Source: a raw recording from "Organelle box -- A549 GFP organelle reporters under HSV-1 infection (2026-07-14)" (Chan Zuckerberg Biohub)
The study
Live human lung adenocarcinoma cells (A549), each well carrying one GFP-tagged organelle marker, were left uninfected or infected with mCherry-tagged herpes simplex virus 1 at MOI 3 and imaged every 3 h on a spinning-disk confocal.

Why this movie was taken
It is one of 18 uninfected fields for this marker (32 infected), a reference for the infected wells; nobody chose it for what it shows. Four panels show one field. Top left: GFP-PNPLA2, a lipid droplet marker, as a maximum projection that may not span the whole cell depth. Top right: label-free phase, one plane. Bottom left: the virus's mCherry channel, one plane; no virus was added here. Bottom right: Hoechst (DNA), one plane. Seven frames, 0 to 18 h after virus was added to the infected wells; 0.351 µm per pixel. Contrast is fixed, fluorescence has gamma 0.7, and bright parts can saturate. Bleaching, drift and focus are uncorrected. Cells can move, divide or detach unseen between frames.

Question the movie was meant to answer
Without virus, how do the GFP-PNPLA2 signal, cell shape and cover, and nuclei look over 18 h, and does any of them change?

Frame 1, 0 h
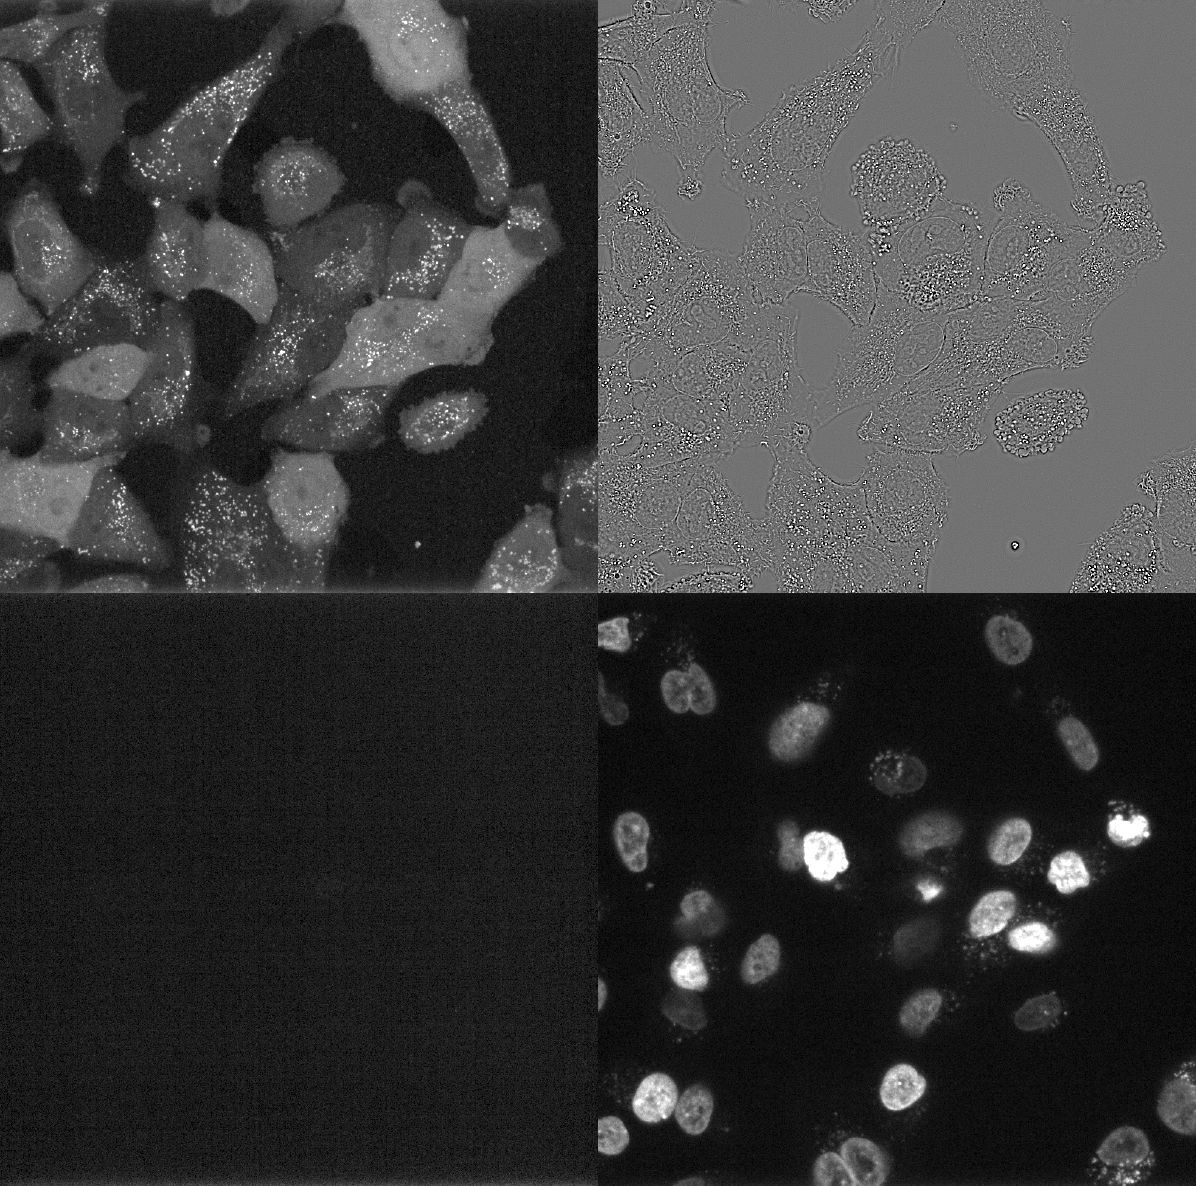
These A549 cells, a lung adenocarcinoma line with alveolar type II-like traits, store neutral fat in lipid droplets. PNPLA2 (ATGL) works at the droplet surface, cutting the first fatty acid from triglyceride and so supplying fuel and membrane precursors; its activity is raised by the co-activator ABHD5 (CGI-58) and lowered by inhibitors such as G0S2 (PMC3198459). GFP-PNPLA2 therefore reports where the lipase sits, not how fast it works. The infected wells ask whether HSV-1 disturbs this; this well shows what culture and imaging do alone.

At the start, most cells are spread and attached in a loose, subconfluent sheet covering about 63% of the field. Many hold GFP puncta, often gathered near the nucleus, probably lipase on droplets, over a diffuse pool. A few cells have a bright diffuse pool, suggesting higher expression that exceeds droplet binding sites; the pair at the right-hand gap still hold many puncta, so they do not lack droplets. The mCherry channel is empty, as expected without virus.

The population is not uniformly healthy. Two contracted bodies have knobbly margins that look in phase like rounded surface blebs, and the upper one contains two overlapping nuclear outlines, so it may be two stacked cells or one binucleate cell. Several nuclei are very bright, lobed or compact, including a small dense one, possibly dying or preparing to divide. Hoechst puncta beside some nuclei are probably dye in acidic vesicles, though mitochondrial DNA is possible. Uneven nuclear brightness may also reflect dye uptake or efflux, DNA content or focus.

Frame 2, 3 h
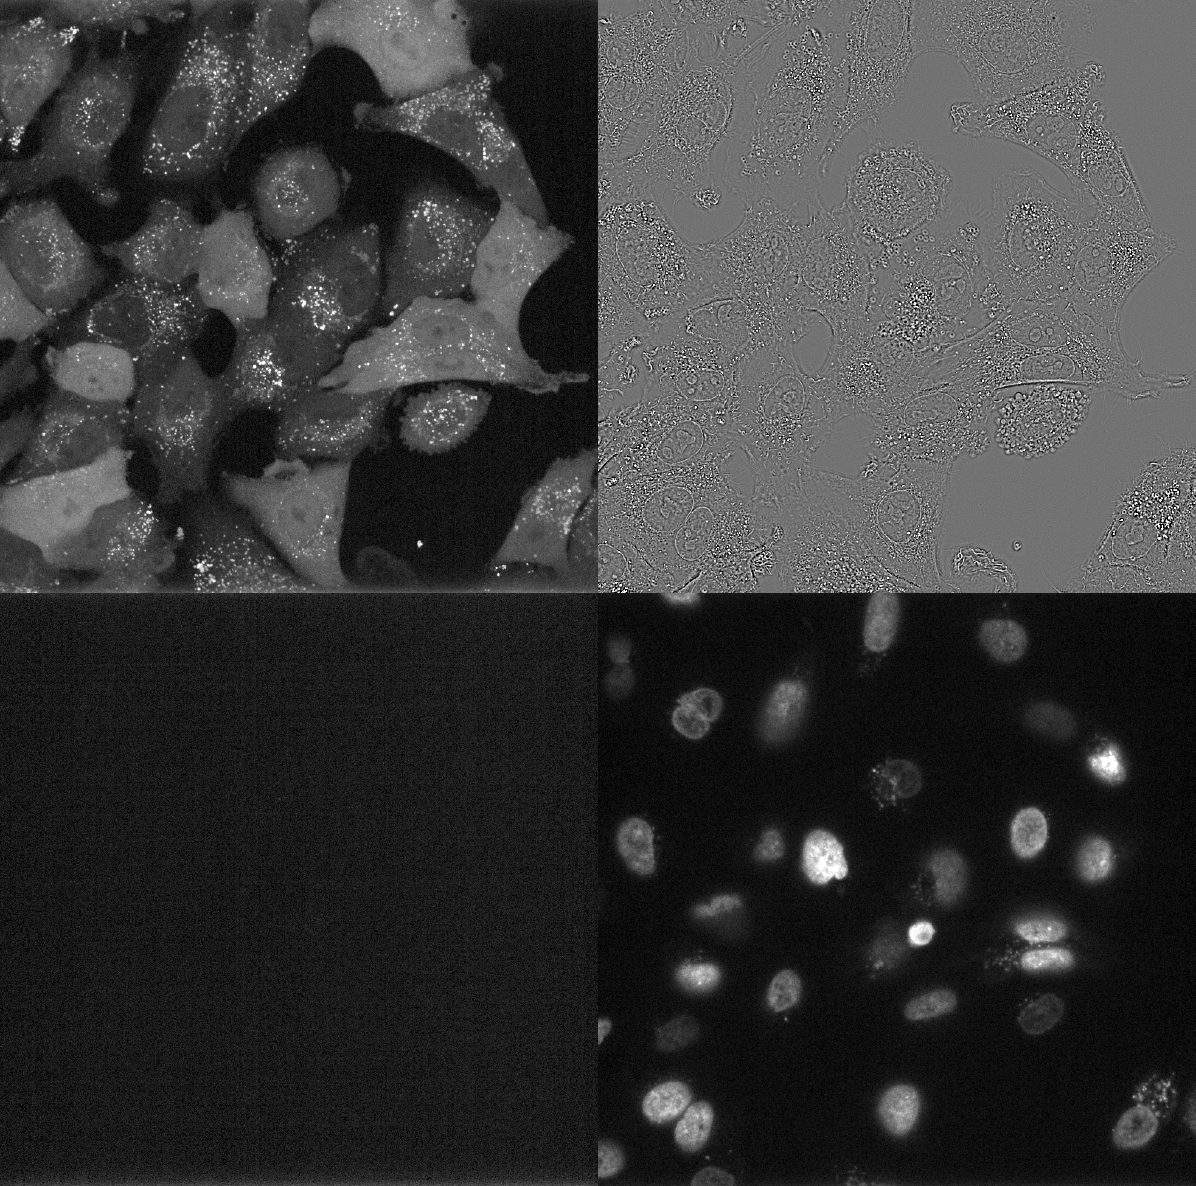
The cells are flattening and extending over the substrate, which suggests they are still settling after plating or handling; cover rises from about 63% to 68% of the field. The bright, diffuse cells near the right-hand gap and at the lower free edge now have taut, concave margins, as expected for actomyosin tension between adhesions, and one long cell sends a process into open space. The two rounded bodies remain attached, the upper one with a smoother margin.

The suspicion about bright, lobed nuclei needs narrowing: one near the right edge is now a smooth, dimmer oval. Most nuclei in the field dim together here, so the fading is mainly a change of focal plane; the smoother outline could be real relaxation or a different slice, in a cell that was already spread. The small dense nucleus has instead rounded up into a compact sphere, favouring pyknosis and death over division. No clear division is visible.

GFP-PNPLA2 keeps its punctate and diffuse cells. Puncta in two central cells form coarser perinuclear clusters, probably gathered or enlarged droplets; lipolysis cannot be inferred. The mCherry channel stays empty.

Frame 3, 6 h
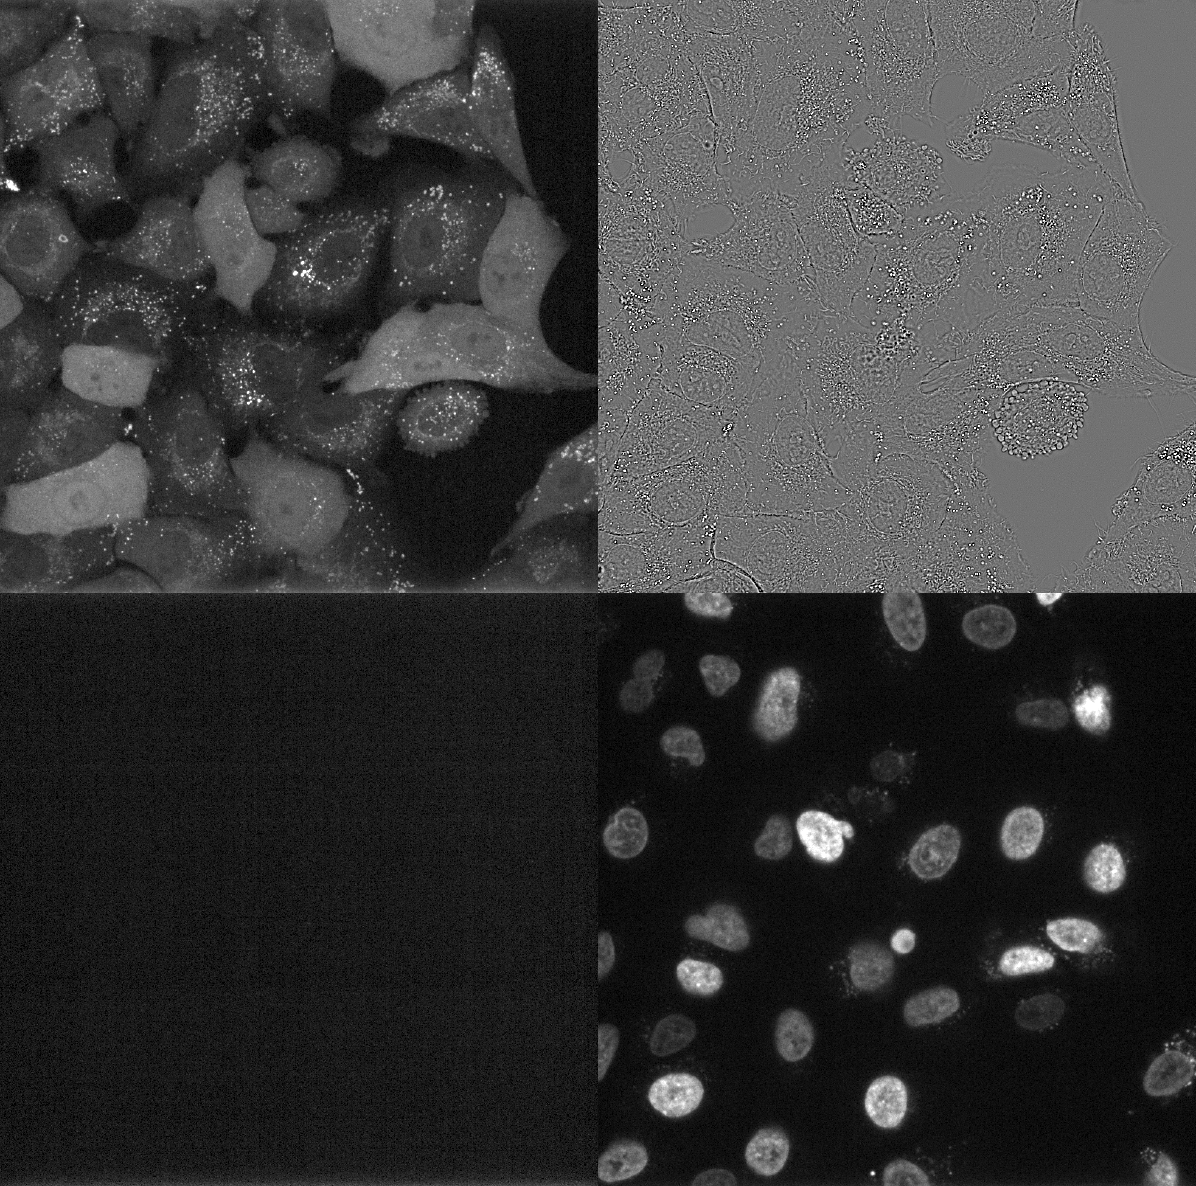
The cells keep spreading and close many gaps within the sheet, raising cover to about 77%, while one at the lower edge advances over bare substrate. Most tracked nuclei look much broader and sharper than at 3 h, but compared with 0 h their typical area is only about 10% larger. Some flattening with spreading is likely; most of the contrast with 3 h is focus.

A paired nuclear profile at upper left has probably resolved into two separate nuclei in neighbouring cells. This could be daughters separating after division or overlapping cells moving apart; no mitotic figure was caught. The upper rounded cell now has a smaller, GFP-containing body beside it, with faint Hoechst profiles in both. Two overlapping nuclear outlines already lay there at 0 h, so this is more likely a pair moving apart than a fresh division or fragmentation. The lower rounded cell stays attached but blebbed over its whole surface, suggesting cortical stress or incomplete spreading; blebs also occur in healthy spreading cells (PMC6391022). The dense spherical nucleus keeps its size but is dimmer while its neighbours brighten, consistent with a dead nucleus.

The coarse GFP-PNPLA2 cluster has loosened in one central cell but stays tight and coarse in the other, so droplets regroup independently in neighbouring cells. Detectable puncta and the diffuse pool are both weaker than at 3 h, as thinning or bleaching would give. The mCherry channel is still empty, so none of this needs virus.

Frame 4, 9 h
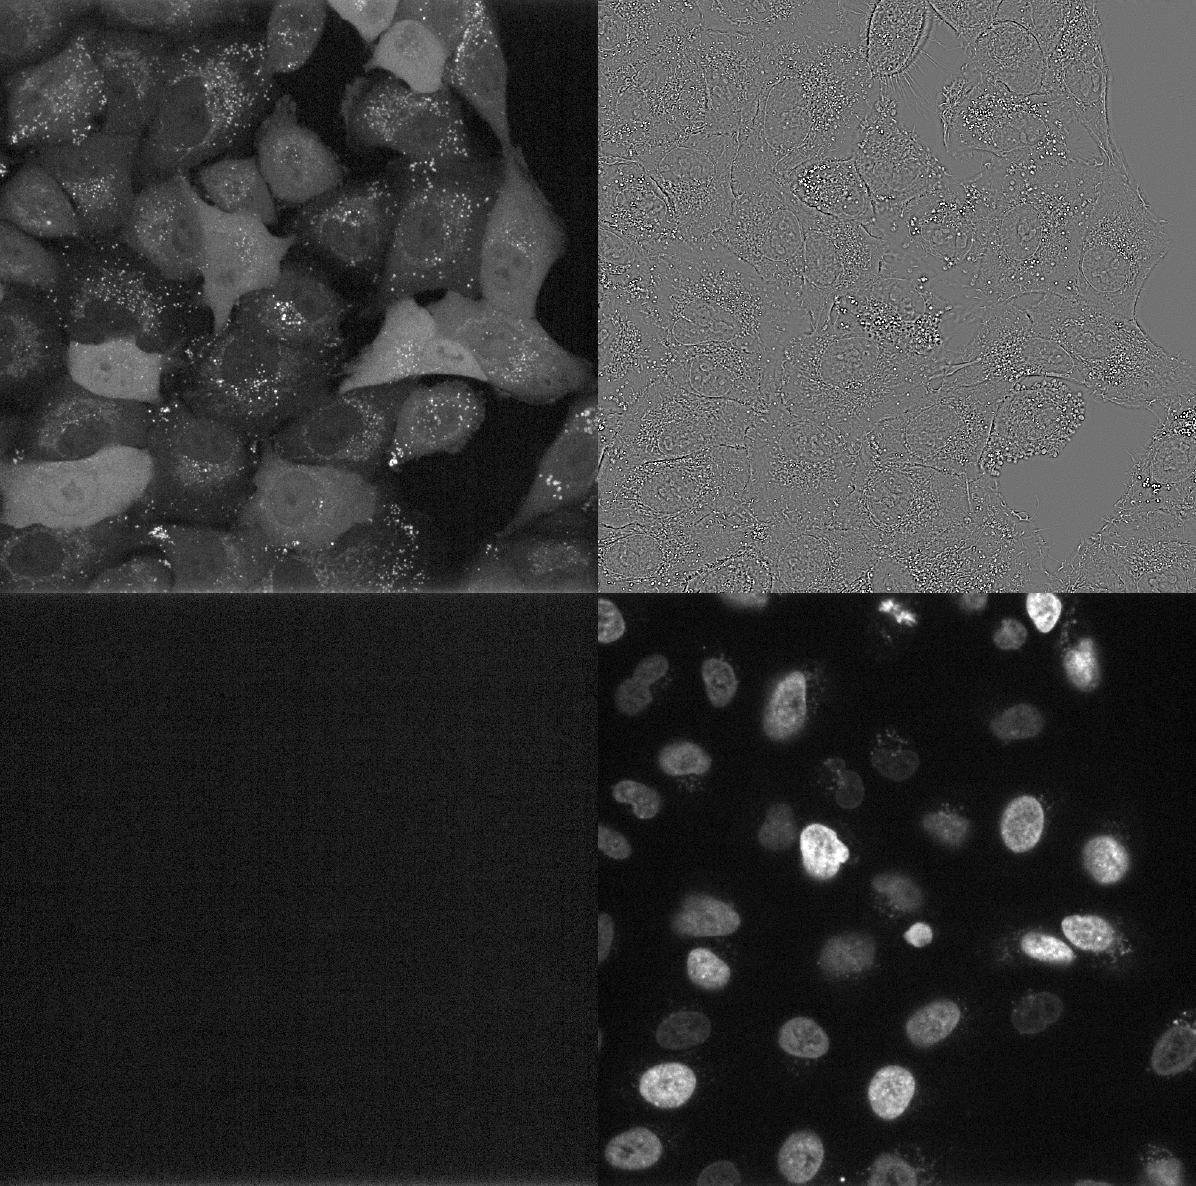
The culture is proliferating: one cell at the top edge is in mitosis, the first caught here. Its large oval nucleus of 6 h is now condensed, irregular chromatin, probably prometaphase or metaphase, and the cell has rounded up while retraction fibres hold it to the substrate. Three other cells probably divided unseen. The diffuse-bright cell at the top, a droplet-rich central cell and one at the left edge each gave way to two neighbours with smaller nuclei; the central nucleus of about 250 square micrometres was replaced by two of about 125 and 145. Both probable central daughters carry GFP-PNPLA2 puncta, so droplets were probably shared out; both at the top stay diffuse, consistent with an inherited expression level.

The poorly spread cells are starting to recover. The lower one has flattened on the side that meets the sheet, but blebs still ring its free side, so its recovery is only partial. The upper one is now angular, with a thin skirt of membrane in place of its knobs. Its smaller companion also has a nucleus, making fragmentation unlikely. The dense nucleus persists without clear fragmentation. The mCherry channel remains empty.

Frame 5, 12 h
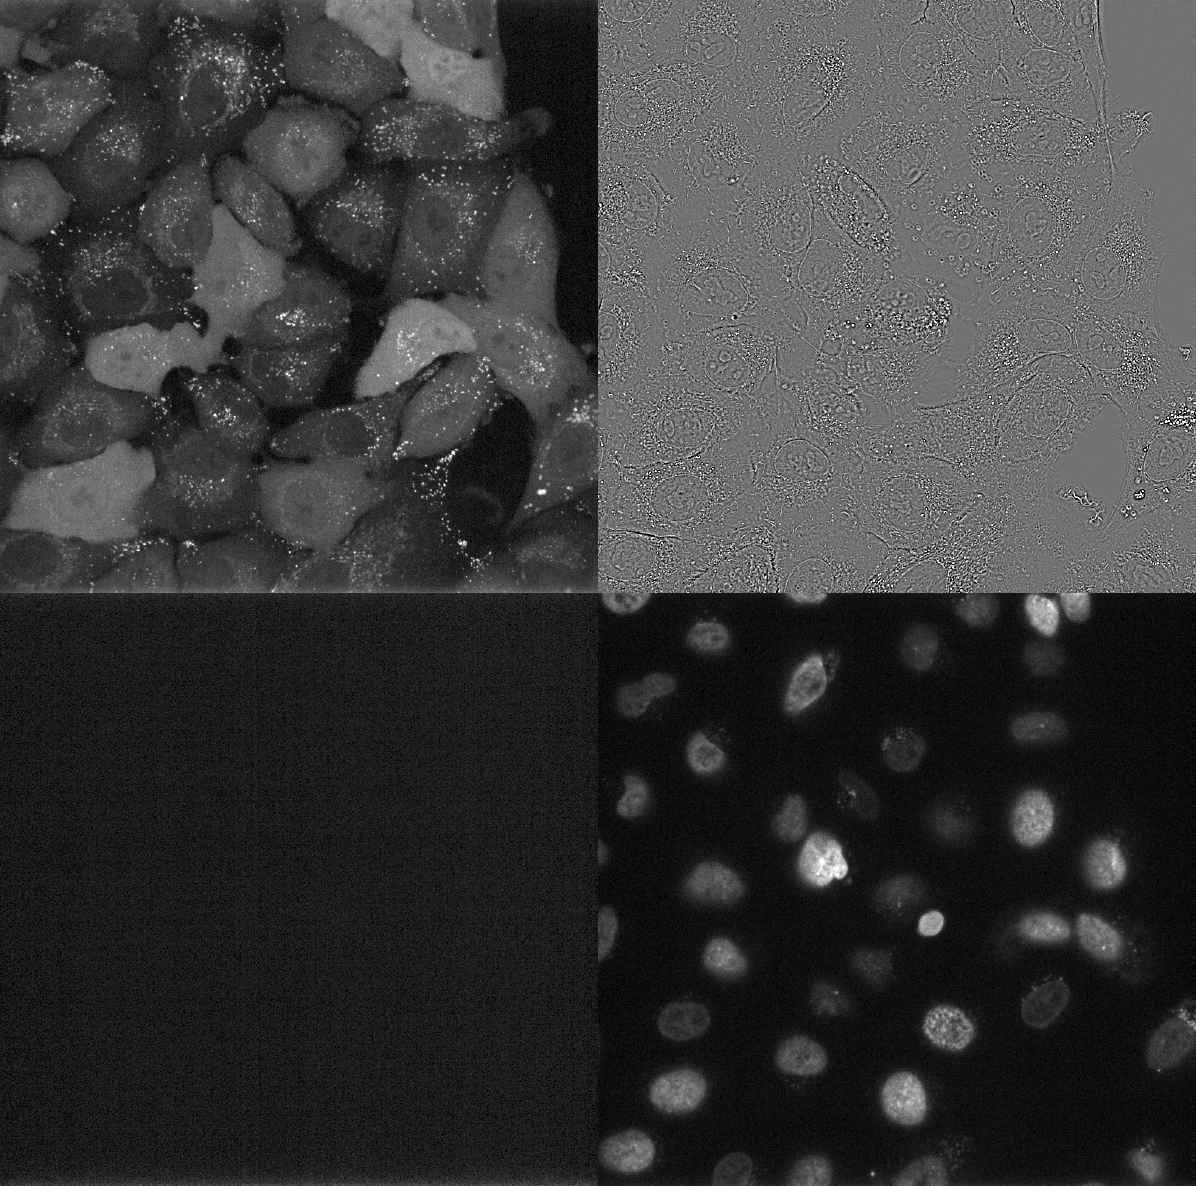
The culture keeps dividing and filling space, with about 84% of the field covered. The mitotic cell at the top edge has apparently finished: a spread cell with a small, dim interphase nucleus now lies there, though its sister cannot be identified and may be outside the field. In the centre, one large, droplet-containing cell has probably divided unseen, giving two neighbours with smaller nuclei, both carrying GFP-PNPLA2 puncta. Below them, a nucleus that was evenly stained now has coarse, granular chromatin within an oval outline, in a cell that is still flat, suggesting prophase.

The formerly blebbed lower cell is now elongated and smooth-edged, its blebs gone in phase, with an oval nucleus; the upper pair has spread further. Blebbing was therefore reversible rather than a step to death. A droplet-rich cell pushes a process into the right-hand gap while its spindle-shaped neighbour pulls back.

The dense nucleus remains smooth and unfragmented, and its size has been steady at about 62–66 square micrometres since 3 h. That weakens the case for progressive apoptosis; an inert corpse is possible. Punctate and diffuse GFP-PNPLA2 patterns coexist, even within one cell: the bright cell on the right holds a coarse cluster of puncta over its diffuse pool. mCherry stays empty.

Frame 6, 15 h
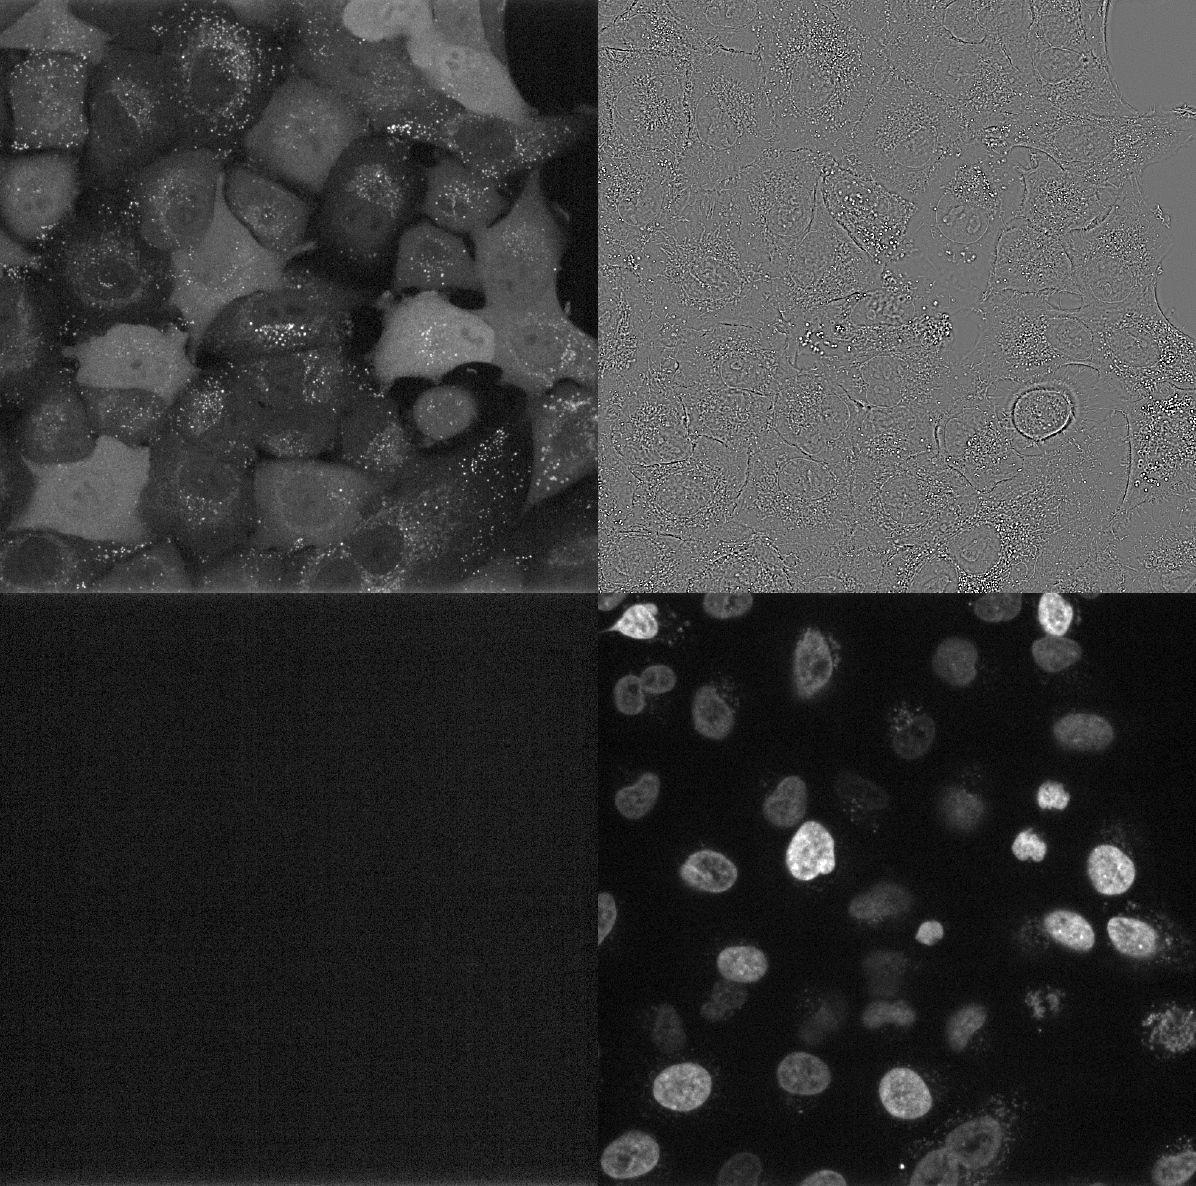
Division is now the main activity. Near the right-hand gap, one large nucleus has given way to two small, bright, compact ones in adjacent cells, as expected in late telophase or early G1 before chromatin decondenses; each covers less than half the parent's area, and both cells carry GFP-PNPLA2 puncta. The granular nucleus of 12 h has been replaced by two smaller, evenly stained nuclei, supporting the prophase reading. A lower-left cell probably also divided unseen. Below the bright cell on the right, the formerly blebbed cell has rounded into a sphere with broken-up chromatin and no nuclear outline, suggesting prometaphase. It held about 30 strong GFP puncta at 12 h but now shows only a few over an unchanged diffuse pool; rounding may lift droplets out of the projected depth. Coarse chromatin in an edge cell may mark another prophase.

A droplet-bearing cell has spread a broad sheet across the lower gap; two nuclei touch inside its shared ring of puncta, so it may be binucleate. The upper migrating cell advances and leaves clustered puncta toward its rear. The central diffuse cell is dimmer, probably thinner as it spreads, though bleaching may contribute. The dense nucleus is more angular but unfragmented. The condensed chromatin makes this rounding mitotic; mCherry stays empty, as expected without virus.

